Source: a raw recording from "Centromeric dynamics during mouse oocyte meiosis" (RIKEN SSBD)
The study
A collection of confocal time-lapses of mouse oocytes on SUMO, PIAS ligases, Sgo2 and PP2A at centromeres, and on centromeric cohesion.

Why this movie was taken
It is one of several oocytes expressing mNeonGreen-PIAS(dn)-Rec8f-CENP-C, dominant-negative PIAS tethered to kinetochores through what is, by its name, a cleavable Rec8 fragment. Companion movies use a non-cleavable version, Rec8f(nc). Left panel: fluorescence, a maximum projection of 10 planes 2.6 µm apart, with the fusion in green and chromosomes (H2B-mCherry) in magenta. Right panel: transmitted light, middle plane only. 147 frames about 6.02 min apart, 0 to 879 min; the meiotic stage at the start is not recorded. 0.119 µm per pixel, 30 µm field. Limits: depth is lost in the projection, and the two panels do not show the same depth. Contrast is fixed per channel for this movie, so a weak channel may show mostly background. Images are smoothed (gamma 0.8), bleaching is uncorrected, 2 frames are black, and jumps of the whole field are probably re-centring. The recording was not chosen for what it shows and may be uneventful.

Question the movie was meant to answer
Where is the tethered fusion over time, if it can be detected, and how do the chromosomes behave in an oocyte expressing it? (Inferred from the record.)

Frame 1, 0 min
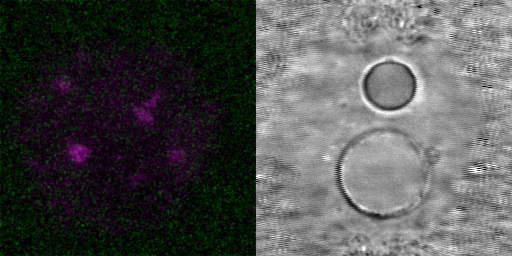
The oocyte is probably still in prophase I arrest, its large nucleus (the germinal vesicle) intact: a faint H2B-mCherry haze fills a round area about 23 µm across, as expected of unincorporated histone held inside an envelope. Chromatin forms a few diffuse clumps, not compact bivalents. One or two lie against the rims of the spheres seen in transmitted light, but no chromatin shell encloses the larger one, about 10 µm wide and probably the nucleolus. Companion oocytes do show a perinucleolar rim at this stage. The pattern here looks nearer the non-surrounded-nucleolus state, which in other work marks less competent oocytes [PMC10380668], though the weak signal could hide a thin shell. The smaller, more refractile sphere may be a second nucleolus or an oil droplet left by microinjection.

Normally, when arrest is released, the envelope breaks down, 20 bivalents condense and a spindle aligns them. At anaphase I, separase cleaves Rec8 cohesin along the arms, while Sgo2-PP2A keeps centromeric Rec8 dephosphorylated and protected, so sister chromatids stay paired until meiosis II.

Here CENP-C should carry dominant-negative PIAS to kinetochores, where it would interfere with local SUMO ligase activity. The Rec8 linker presumably lets separase release PIAS at anaphase I, limiting interference to the time before cleavage, unless centromeric protection also shields the linker. For now the mNeonGreen fusion shows no discrete centromeric spots above noise, so either little has been made or it is below detection.

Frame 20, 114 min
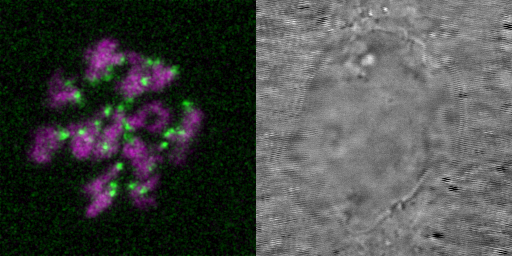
The oocyte has resumed meiosis and entered prometaphase I. Germinal vesicle breakdown starts between 78 and 84 min: the envelope and both spheres are still present at 78 min, at 84 min the smaller sphere is gone and the larger is a rough-edged body perhaps 6–7 µm across, and by 90 min that has gone too. Folded lines that are probably envelope remnants remain from about 102 min. Rising CDK1 activity normally drives this, disassembling lamina and nucleolus together. Loss of both spheres makes an oil droplet less likely, so the smaller one was probably a second nucleolus.

H2B-mCherry strengthens on chromatin by 78 min, just before breakdown; by 114 min condensation has resolved separate bivalents, one ring-shaped, still scattered and unaligned.

The fusion first forms faint spots at 90 min, is clear at 96 min and brightens by 114 min, with many spots at chromosome ends, where telocentric mouse chromosomes carry their centromeres. CENP-C targeting therefore appears to work. The timing, within minutes of envelope loss, suggests that breakdown admits a cytoplasmic pool, though new translation or stronger CENP-C binding in M phase could contribute.

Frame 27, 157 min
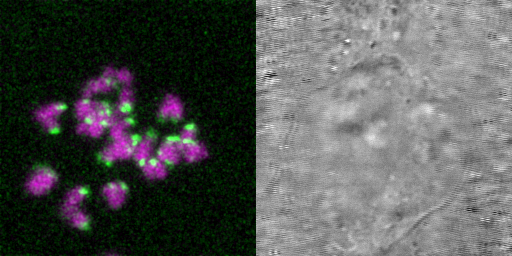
The oocyte is still in prometaphase I, rearranging its bivalents without yet forming a plate. The bivalents have become shorter and denser with sharper H2B-mCherry outlines, as continued condensin-driven compaction would produce. From about 144 min they also redistribute: most gather into an irregular, curved chain, while several lie apart around a widening chromatin-poor space. In normal mouse oocytes, a microtubule mass grows among the chromosomes at this stage and pushes them outward into a belt before biorientation. That could explain the gap, but the spindle is unlabelled.

Some separate bivalents, including two bent ones at 157 min, carry fusion spots at opposite ends, as expected for homologous centromeres held together through the arms. Their axes point in different directions, so they show no common spindle alignment.

The fusion remains at centromeres throughout, consistent with an uncleaved Rec8 linker while separase is normally inhibited. Envelope remnants still partly border the former nuclear area.

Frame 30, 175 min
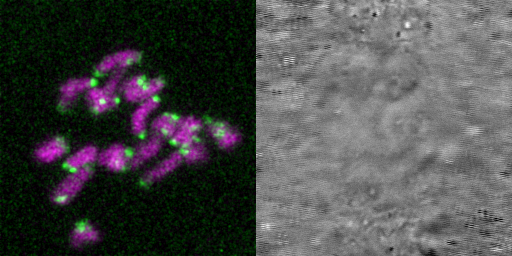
The bivalents are still in prometaphase I, but the forces on them are becoming more directional. The C-shaped bivalent on the outer side, with the fusion at both tips, straightens into a rod between 163 and 169 min, and the V-shaped one nearby opens into a shallow curve. Straightening with centromeres leading at the ends suggests microtubules are pulling homologous kinetochores apart while chiasmata and arm cohesin hold; continued compaction could contribute.

Several rods also share roughly one axis by 169 min, whereas at 157 min they pointed in many directions. This may be the first sign of a common spindle axis, though others stay tilted or end-on and no plate has formed. The crowded chain has loosened into an arc around a chromatin-poor space, consistent with the belt suggested earlier.

The fusion stays on centromeres with no obvious loss, so PIAS(dn) tethering persists without visibly preventing this early reorganisation. Envelope folds are no longer distinct at 175 min, through dispersal or a focus shift.

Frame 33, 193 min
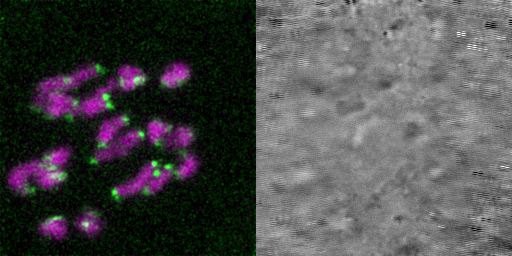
The oocyte remains in prometaphase I, but more of its bivalents now share one axis, strengthening the earlier hint of a spindle axis. The curved bivalent in the middle of the group straightens by 181 min and tilts toward its neighbours' axis. The long rod beside it, with the fusion at both ends, holds that orientation and a span of about 7 µm from 181 to 193 min. Sustained, opposed microtubule forces on homologous kinetochores could explain this, while chiasmata and arm cohesin resist. Sliding along parallel microtubule bundles could also align bivalents before stable end-on attachment, so biorientation is not established.

The chain and arc have broken into smaller groups with chromatin-free gaps, probably as microtubules grow between bivalents. Outlying rounded bivalents may be tilted or end-on; projection hides their axes. There is still no plate and no homolog separation.

The fusion persists at centromeres, as expected before separase activation, and PIAS(dn) does not visibly block this ordering.

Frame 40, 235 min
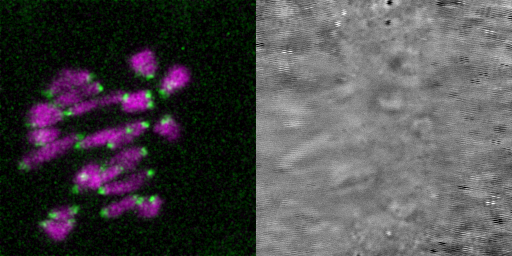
Chromosome congression is beginning, so the oocyte is now in late prometaphase I. By 217 min several rods lie side by side with the fusion at both ends, and this arrangement lasts through 235 min, which strengthens the case for a common spindle axis and for biorientation of at least these bivalents.

Other bivalents join later. The curved outlier beside the group straightens into a rod along the shared axis between 223 and 229 min. A rounded one on the opposite flank, several micrometres from the stack at 217 min, reaches its edge by 229–235 min. Kinetochore motors or chromokinesins probably drive this, though neither is visible here.

Alignment is uneven: rod midpoints remain staggered, and rounded outliers persist. Some of these show their centromeres on the side facing the group, perhaps because both homologs' kinetochores are engaged toward the spindle, although tilt in the projection could mimic this.

Homologs remain joined and the fusion stays centromeric, so tethered PIAS(dn) does not visibly prevent congression from starting.

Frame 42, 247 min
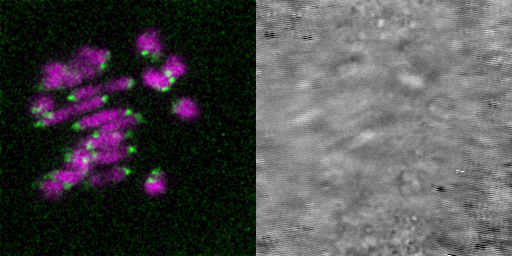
Congression is proceeding unevenly: the rods in the stack stay under opposed tension, while a subset of bivalents remains off to one side, probably held toward one spindle pole. The long rod keeps the fusion at both tips and its span of about 7 µm. The outlier beyond the stack's lower end joins its edge by 247 min. On the opposite flank, two bivalents that touched or nearly touched rod ends at 235 min separate from them, opening gaps of roughly a micrometre or two by 247 min.

The short bivalent in that group now has its fusion spots at its outer end, and the other flank outliers show centromeres turned broadly toward a common region among them. This weakens the earlier reading that their centromeres face the group, and suggests several are pulled mainly toward one pole. The pole is unlabelled and projection hides depth, so attachment remains a guess. Such transient misattachment is common in normal mouse oocytes, so PIAS(dn) need not be responsible.

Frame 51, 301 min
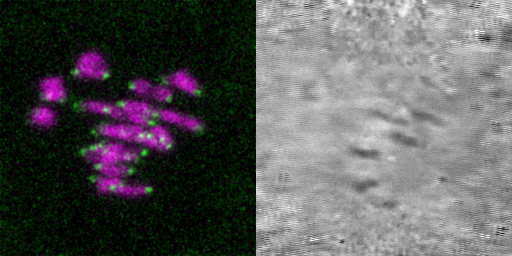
The oocyte is still in late prometaphase I, and individual bivalents are reorienting while the spindle as a whole may turn. The shared rod axis swings about 30° between 247 and 301 min. The streaks in transmitted light turn the same way, but they overlie the rods and are largely the bivalents themselves, so they do not show separately that the spindle rotates.

The rounded outlier below the stack becomes a bent rod with the fusion at both tips by 253 min, straightens by 265 min and reaches the stack's lower edge by 301 min. This fits a change to opposed attachment followed by congression, and shows that one-sided centromeres at 247 min need not mean lasting one-pole attachment.

Congression is not one-way: the former flank outliers are gone by 277 min while two bivalents lie off the opposite flank, and another separates from the upper stack by 289 min. Rotation in depth prevents tracing identities, so pole-to-pole movement is unproven. Rods stay staggered, with no tight plate. Homologs remain joined and the fusion stays centromeric, with no sign of separase cleavage.

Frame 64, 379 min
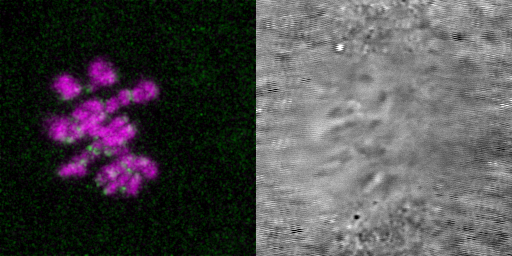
The oocyte gathers its bivalents into a rough plate, still late prometaphase I, but does not hold this order. The two outliers on one flank reach the group's edge by 325–337 min, and chromosome spread along the shared axis shrinks from about 19 µm to roughly 10 µm by 355 min. At 337 min several parallel rods carry the fusion at both ends, as opposed kinetochore attachments would produce.

The rod axis swings through about 40° overall, so the spindle may still be rotating; transmitted light cannot confirm it, because its streaks follow the rods they overlie. By 367–379 min the stack breaks into clumps separated by gaps. Several chromosomes now carry the fusion on sides facing the group, and others look rounded, which could mean lost alignment or tilting toward an end-on view.

Two separating homolog sets are not evident, but individual homolog separation cannot be excluded. Fusion spots look weaker at 379 min; depth, bleaching or early linker cleavage could explain this, so one frame does not establish separase activity.

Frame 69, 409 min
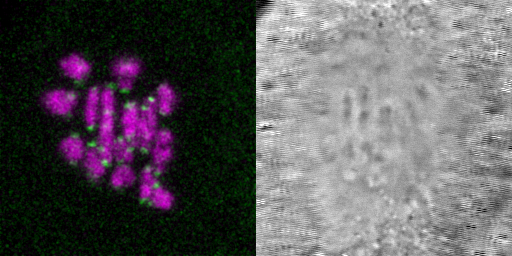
The oocyte is still in late prometaphase I, and its joined bivalents turn sharply while alignment remains incomplete. The rod axis swings by very roughly 60 to 70° between 379 and 403 min. Rounded outliers largely keep their places, so the group does not turn as one rigid body; either the spindle rotates, or the bivalents reattach along a new axis. Transmitted light cannot decide, because its streaks coincide with individual rods and no fibres are resolved beyond them.

By 409 min several central rods lie parallel with the fusion at one or both visible ends, consistent with opposed pulling. Their return suggests that tilt explained part of the disorder at 379 min. Outliers beyond both rod ends, several with centromeres facing inward, may be arms-outward chromosomes held near the poles. PIAS(dn) could contribute to this slow alignment, but there is no control here.

Clear centromeric spots return, so the dimming at 379 min was probably not linker cleavage. The oocyte edge enters the field by 391–403 min, hinting at approach to the cortex, although recentring or whole-oocyte movement could contribute.

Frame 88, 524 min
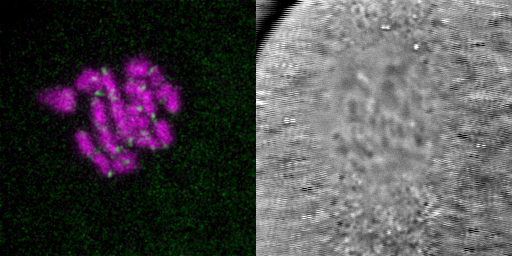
The oocyte gathers most outlying bivalents but still does not complete metaphase I alignment. The two beyond one end of the rods at 427 min are drawn in by 470 min, and chromosome spread along the rod axis falls from about 18 µm to 12–14 µm by 488 min, fitting kinetochore-driven congression. Midpoints stay staggered, and pieces project again at 506 min.

One rounded bivalent stays beside the stack throughout and is tapered from 488 min, its centromeres mainly facing inward and its tip outward, as if the spindle holds its kinetochores while its arms trail. Lying to the side, it fits polar trapping poorly.

The rod axis tilts by 470 min, returns by 488 min and tilts the opposite way by 524 min, so the spindle probably rocks. The chromosomes now lie about 3 µm nearer the oocyte edge, which recentring alone cannot explain; migration toward the cortex is likely, though oocyte rotation remains possible.

About seven hours after breakdown, no homolog sets separate. Fusion spots are dimmer but still centromeric; bleaching or depth could explain this, without requiring cleavage.

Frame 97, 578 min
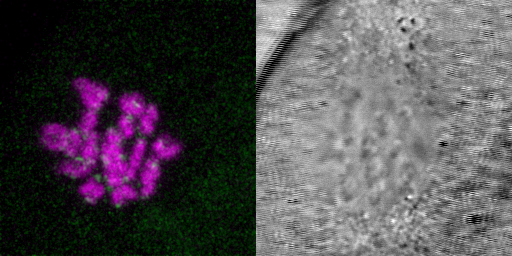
The oocyte remains in late prometaphase I, and its bivalents turn largely as a group without settling into a plate. From 524 to 578 min the rod axis turns about 40°, while the tapered outlier and, from 554 min, other rounded bivalents circle the same way. Unlike at 379–409 min, this coordinated motion suggests the spindle, or the whole oocyte, is rotating.

Parallel rods at 530 and 554 min give way by 566 min to a dense centre ringed by rounded bivalents, several with centromeres inward, then rods reappear. Tilt in the projection probably contributes, but persistent outliers indicate incomplete congression. The tapered one now lies nearer one rod end with its tip still outward, so polar trapping is more plausible than I suggested at 524 min.

The chromosomes edge another 1–2 µm toward the cortex, continuing the slow approach. About eight hours after breakdown, no two homolog sets have separated. Weak fusion spots remain centromeric, giving no sign of linker cleavage; an unsatisfied spindle checkpoint could be restraining separase.

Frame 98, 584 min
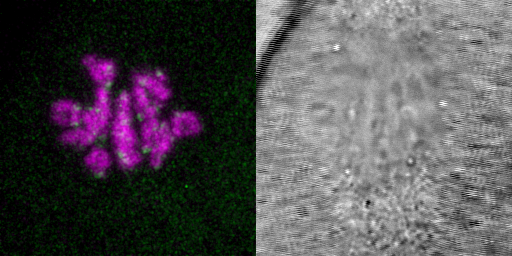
The oocyte is still in late prometaphase I, with its central bivalents straightening along a shared axis but forming no plate. The axis of the central rods turns perhaps 10 to 15°, as continued opposed pulling on their kinetochores could produce. The rounded outliers keep almost the same arrangement around the group, so this interval does not continue the collective turning of 524–578 min. The rods are probably adjusting locally, or tilting in depth; transmitted light resolves no spindle fibres apart from the chromosomes to tell which.

The ring-shaped outlier on one flank now shows two fusion spots on its inner side, about 2 µm apart along the rod axis, with its arms outward. Its homologous kinetochores may be engaging the spindle edge from opposite poles, which would fit poorly with polar trapping, although attachments are not visible.

The centromeric spots are clearer at 578 min than noise and clearer still now, so depth or noise explains part of their earlier weakness. With homologs still joined, nothing indicates linker cleavage or anaphase.

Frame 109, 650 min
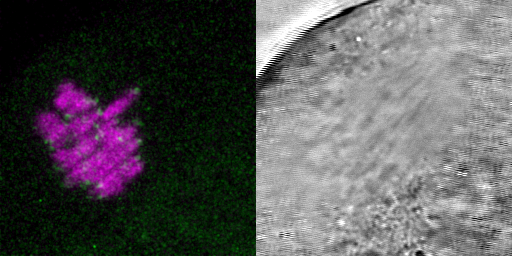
The oocyte now comes closest to metaphase I alignment, forming a dense though uneven plate. The upper flank bivalents draw in by 596–608 min. At 614 min several centromeres carry the fusion in a row along one pole-facing edge, as if kinetochores have reached similar positions. The outlier on the flank persists through 614 min but is no longer separate by 638 min. Spread along the rod axis falls from about 14 µm to roughly 8–9 µm for the main group, with fusion spots along both edges, fitting opposed kinetochore pulling.

The rod axis turns about 50° between 614 and 638 min. Fine fibres beyond the chromosomes, probably the spindle's own microtubule bundles, turn with it, so the spindle does rotate in this view. The direction to the nearest oocyte edge shifts the same way by about 20°, so turning or displacement of the whole oocyte probably contributes. Meanwhile the plate comes within about 3 µm of the edge, from 6 µm, lying side-on with the rod axis parallel to the cortex.

Alignment is still not secure: by 650 min one rod projects 2–3 µm beyond the plate, with fusion spots near both ends, perhaps a bioriented bivalent oscillating. About nine hours after breakdown, homologs remain joined and the fusion centromeric, so PIAS(dn) does not visibly prevent this late congression, and nothing indicates separase cleavage.

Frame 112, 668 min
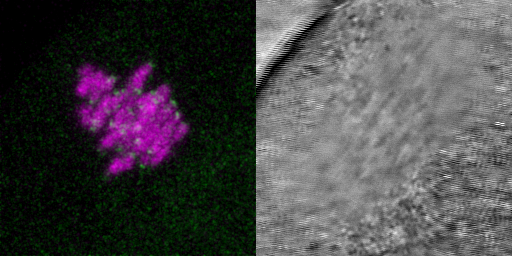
The oocyte loses part of the alignment it had just gained and is still in late prometaphase I. The dense plate loosens into clumps. A bivalent at the edge opposite the projecting rod detaches by 662–668 min with its fusion spots facing inward and arms outward, and the group on one flank separates from its neighbours, with centromeres on the side facing the plate. Homologs in anaphase would lead with their centromeres, so this looks like unstable attachment, probably kinetochores being released and recaptured, rather than segregation.

The projecting rod does not return, weakening my idea of a brief oscillation. A single rod about 8 µm long seems to be present at 656 min, but only a 4 µm piece stands apart later. Two bivalents in line, or tilting, could explain this. Fusion spots near both ends favour an intact bivalent over a separated homolog, though the inner spot may be a neighbour's.

The rod axis only rocks, with no clear cortical approach. The fusion stays centromeric, so linker cleavage is still not indicated.

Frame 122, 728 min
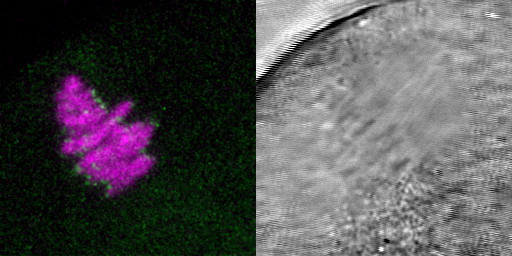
The oocyte restores the alignment it had lost, and this plate is better ordered than the one at 650 min, now close to metaphase I. Long parallel rods reappear by 680–686 min with the fusion at many ends. The separated pieces at 668 min are drawn in, although at 698 min one still stands off, with a spot at its outer tip. By 710 min the flank group has merged, and spread along the rod axis falls from about 13 to 9–10 µm. Rows of centromeres now line both pole-facing edges through 728 min, as expected if most bivalents are bioriented under balanced pulling, so the disorder at 668 min was recoverable.

A central rod still projects poleward, so congression is incomplete. The rod axis, turned some 15°, lies roughly parallel to the nearest oocyte edge, with no clear approach; migration normally leads with a pole.

Over ten hours after breakdown, homologs remain joined and the fusion centromeric, so neither separase cleavage nor anaphase is evident.

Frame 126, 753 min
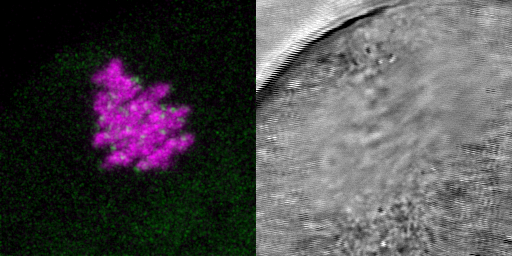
The oocyte keeps its bivalents in one rough plate but does not tighten it, so it remains in late prometaphase I or close to metaphase I. The rod axis steepens by perhaps 15° to 735–741 min, then swings back about as far by 753 min. The fibres beyond the plate show no matching swing, so the bivalents may be rocking within the spindle as much as the spindle itself. The chromosomes also shift in the field roughly parallel to the oocyte edge without nearing it; recentring, spindle drift or oocyte rotation could produce this.

The central rod still projects toward one pole, with the fusion at its tip from 735 to 747 min, so this bivalent's offset is not a brief oscillation. By 753 min the centromere rows seen at 728 min are less continuous, and many spots overlie the chromatin. Tilt in the projection or renewed staggering of bivalents could explain this.

No two homolog sets separate, and the fusion stays centromeric, so separase cleavage of the linker is still not evident.

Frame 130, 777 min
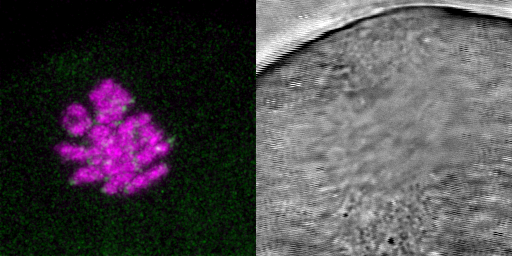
The oocyte loosens its plate again and remains in late prometaphase I. At 759 min its bivalents briefly look best ordered, as long parallel rods. The bivalent at the lower edge carries the fusion at both ends at 765 min, consistent with opposed homologous kinetochore pulling. From 765 min gaps widen on one flank: a rounded bivalent becomes a ring, is still touching at 771 min and stands apart by 777 min. Its weak fusion signal faces inward, so its kinetochores are probably still held by the spindle while its arms loop outward.

Chromosome spread along the rod axis rises only from about 11 to 12–13 µm, a milder relapse than the one at 668 min. Kinetochore attachments may be continually released and remade, although slight tilting, with the rod axis flattening by about 10°, may exaggerate the gaps. On the opposite side, a rod keeps the fusion at its poleward tip.

The chromosomes come no nearer the oocyte edge. About eleven hours after breakdown, no two homolog sets separate and the fusion stays centromeric, consistent with continued checkpoint restraint of separase. PIAS(dn) could contribute, but this movie has no control.

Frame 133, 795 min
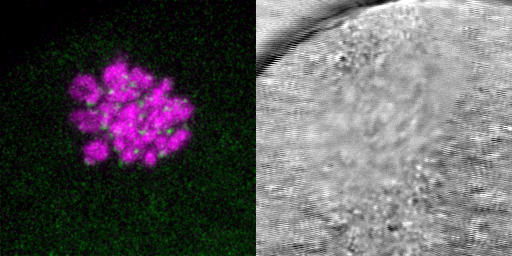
The oocyte still has not secured metaphase I alignment, and its bivalents probably tip in depth as the spindle turns. Parallel rods persist through 783 and 789 min, but by 795 min several at the lower edge look short and round, and many fusion spots lie over the chromatin instead of at its pole-facing edges. The transmitted-light streaks steepen and become less coherent at the same time, which fits a partly end-on view better than sudden loss of attachment by many bivalents.

Not everything is tilt: the ring-shaped bivalent stays apart throughout, with a fusion spot facing the group at 795 min and its arms outward, so it remains uncongressed. The rod below it on that flank holds until 789 min, then appears as a separate round body with a spot at its outer side; detachment or tilt could explain this.

No two homolog sets move apart, although separation of single bivalents cannot be excluded in this projection. The centromeric spots are clearer at 795 min, giving no sign of linker cleavage.

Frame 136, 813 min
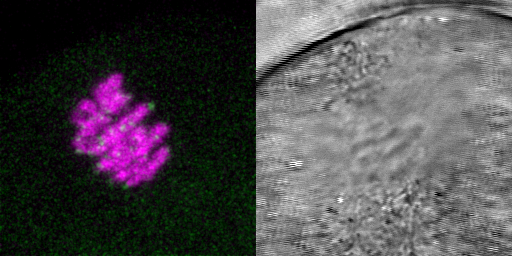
The oocyte pulls its bivalents back into a compact but uneven plate, recovering again to late prometaphase I or close to metaphase I. Round bodies give way to parallel rods from 801 min, and chromosome spread along the rod axis falls from about 14 to 10 µm by 813 min. So quick a recovery supports the tilt suggested at 795 min, though congression probably contributes. The separate round body on the lower flank becomes a short rod at 801 min with the fusion at its outer tip, then aligns with the stack at 807 min, which makes detachment less likely.

The rod axis steepens by about 15° between 807 and 813 min and the transmitted-light streaks follow, so the spindle probably still rocks. A ring-shaped bivalent, perhaps the earlier outlier, now abuts the flank, and rod ends remain staggered.

One central rod, about 7 µm long, carries a clear fusion spot at its poleward tip. No homolog sets separate and centromeric spots remain, so neither anaphase nor linker cleavage is evident.

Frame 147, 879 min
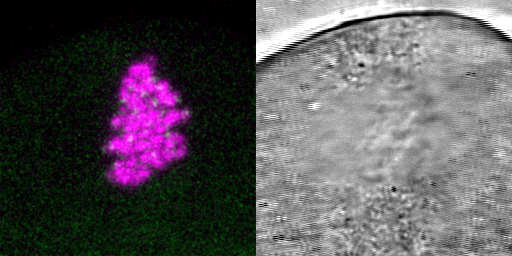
The oocyte reaches its most convincing metaphase I alignment but ends the recording without anaphase. Between 813 and 843 min the rods turn by about 30° and the streaks over the plate by about 20°, so the bivalents, and perhaps the spindle, rotate again. By 843 min the bivalents form a compact plate, about 9 µm along the rod axis, with fusion-bearing centromeres along both pole-facing edges. Several lie just outside the bulk chromatin at 855–867 min, as expected of kinetochores pulled poleward against intact chiasmata.

A lower-edge rod then projects toward one pole, the plate skews, and by 879 min many bodies look short with spots overlying chromatin. Tilt probably contributes, as at 795 min. The spindle still lies side-on to the nearest edge, with no pole-first approach.

About 13 hours after breakdown, no homolog sets separate. Three companion oocytes with the same fusion entered anaphase I about 6 to 7 hours after their own breakdown, so neither the tethered PIAS(dn) nor this imaging regime is enough by itself to block the division, and this oocyte is unusually late. The persistent fusion is consistent with inactive separase, but leaves linker cleavability untested. Checkpoint restraint, an oocyte-specific defect, or a dose-dependent effect of PIAS(dn) could explain the delay; this movie cannot distinguish them.

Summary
Resuming meiosis, the oocyte must biorient its bivalents before separase removes arm cohesin and homologs part. The nucleus was intact at 78 min and had broken down by 90 min. The fusion then appeared at centromeres as bivalents condensed. By 157–193 min the bivalents spread around a chromatin-poor space and began straightening along a shared axis, probably as microtubules pulled homologous kinetochores apart against intact chiasmata. Congression began by 217–235 min but remained uneven, with outliers whose centromeres often faced inward. Rough plates formed near 355, 650 and 728 min, then loosened by 379, 668 and 777 min, although tilt exaggerates some losses. The best alignment came at 843–867 min, before the plate skewed by 879 min. The rod axis turned repeatedly; fibres outside the chromosomes show the spindle turning clearly only at 614–638 min. The chromosomes also drew nearer the cortex, side-on. No two homolog sets separated, about 13 hours after breakdown, whereas three companion oocytes with the same fusion divided after about 6 to 7 hours. An unsatisfied checkpoint could be restraining separase, but this was not measured.

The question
The movie answers this partly. The fusion is undetectable as spots at 0 min, faint at 90 min, clear at centromeres from 96 min and at bivalent ends at 235 min, and lines both pole-facing plate edges at 728 min. It is weaker by 524 min but still centromeric at 879 min. Chromosomes condense, straighten and congress, but alignment is slow and unstable and anaphase does not occur by 879 min. Tethering therefore does not prevent near-complete alignment, and the companions show that it need not prevent anaphase I either, so this oocyte's delay is not typical of the construct. Oocytes with the non-cleavable version also divide. Whether PIAS(dn) slows alignment is not answered, because no oocyte without it was compared. Without anaphase, linker cleavage and release of PIAS(dn) go untested here.

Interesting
1. Alignment is gained and lost repeatedly (650–668 and 728–777 min). Kinetochore attachments may be continually released and remade, perhaps through altered Aurora B/C activity; Aurora B is SUMOylated in mouse oocytes and mutating its site disrupts alignment [PMC11496499]. Instability is fairly certain, its cause is not. An oocyte-specific weakness is also possible: chromatin did not enclose the nucleolus at 0 min. Test: label microtubules and Mad2, track kinetochores in 3D, score fusion level and starting chromatin state, compare with untethered PIAS(dn) and CENP-C alone, and inhibit Aurora kinases mildly.

2. Centromeric fusion dims by roughly a third to a half while H2B-mCherry on chromatin brightens. A companion with the non-cleavable linker dims by a similar fraction before its anaphase, so slow linker cleavage is not needed; bleaching or CENP-C exchange is more likely. Test: FRAP and sparser imaging.

3. The chromosomes move from about 19 µm to 10–11 µm from the nearest visible edge between 409 and 650 min, yet with the rod axis parallel to that edge rather than pole first. The spindle may migrate side-on, or the oocyte may roll in the dish. Confidence is moderate for the approach and low for a migration defect, since only the middle plane shows the edge. Test: image spindle, actin and the whole oocyte, with controls.

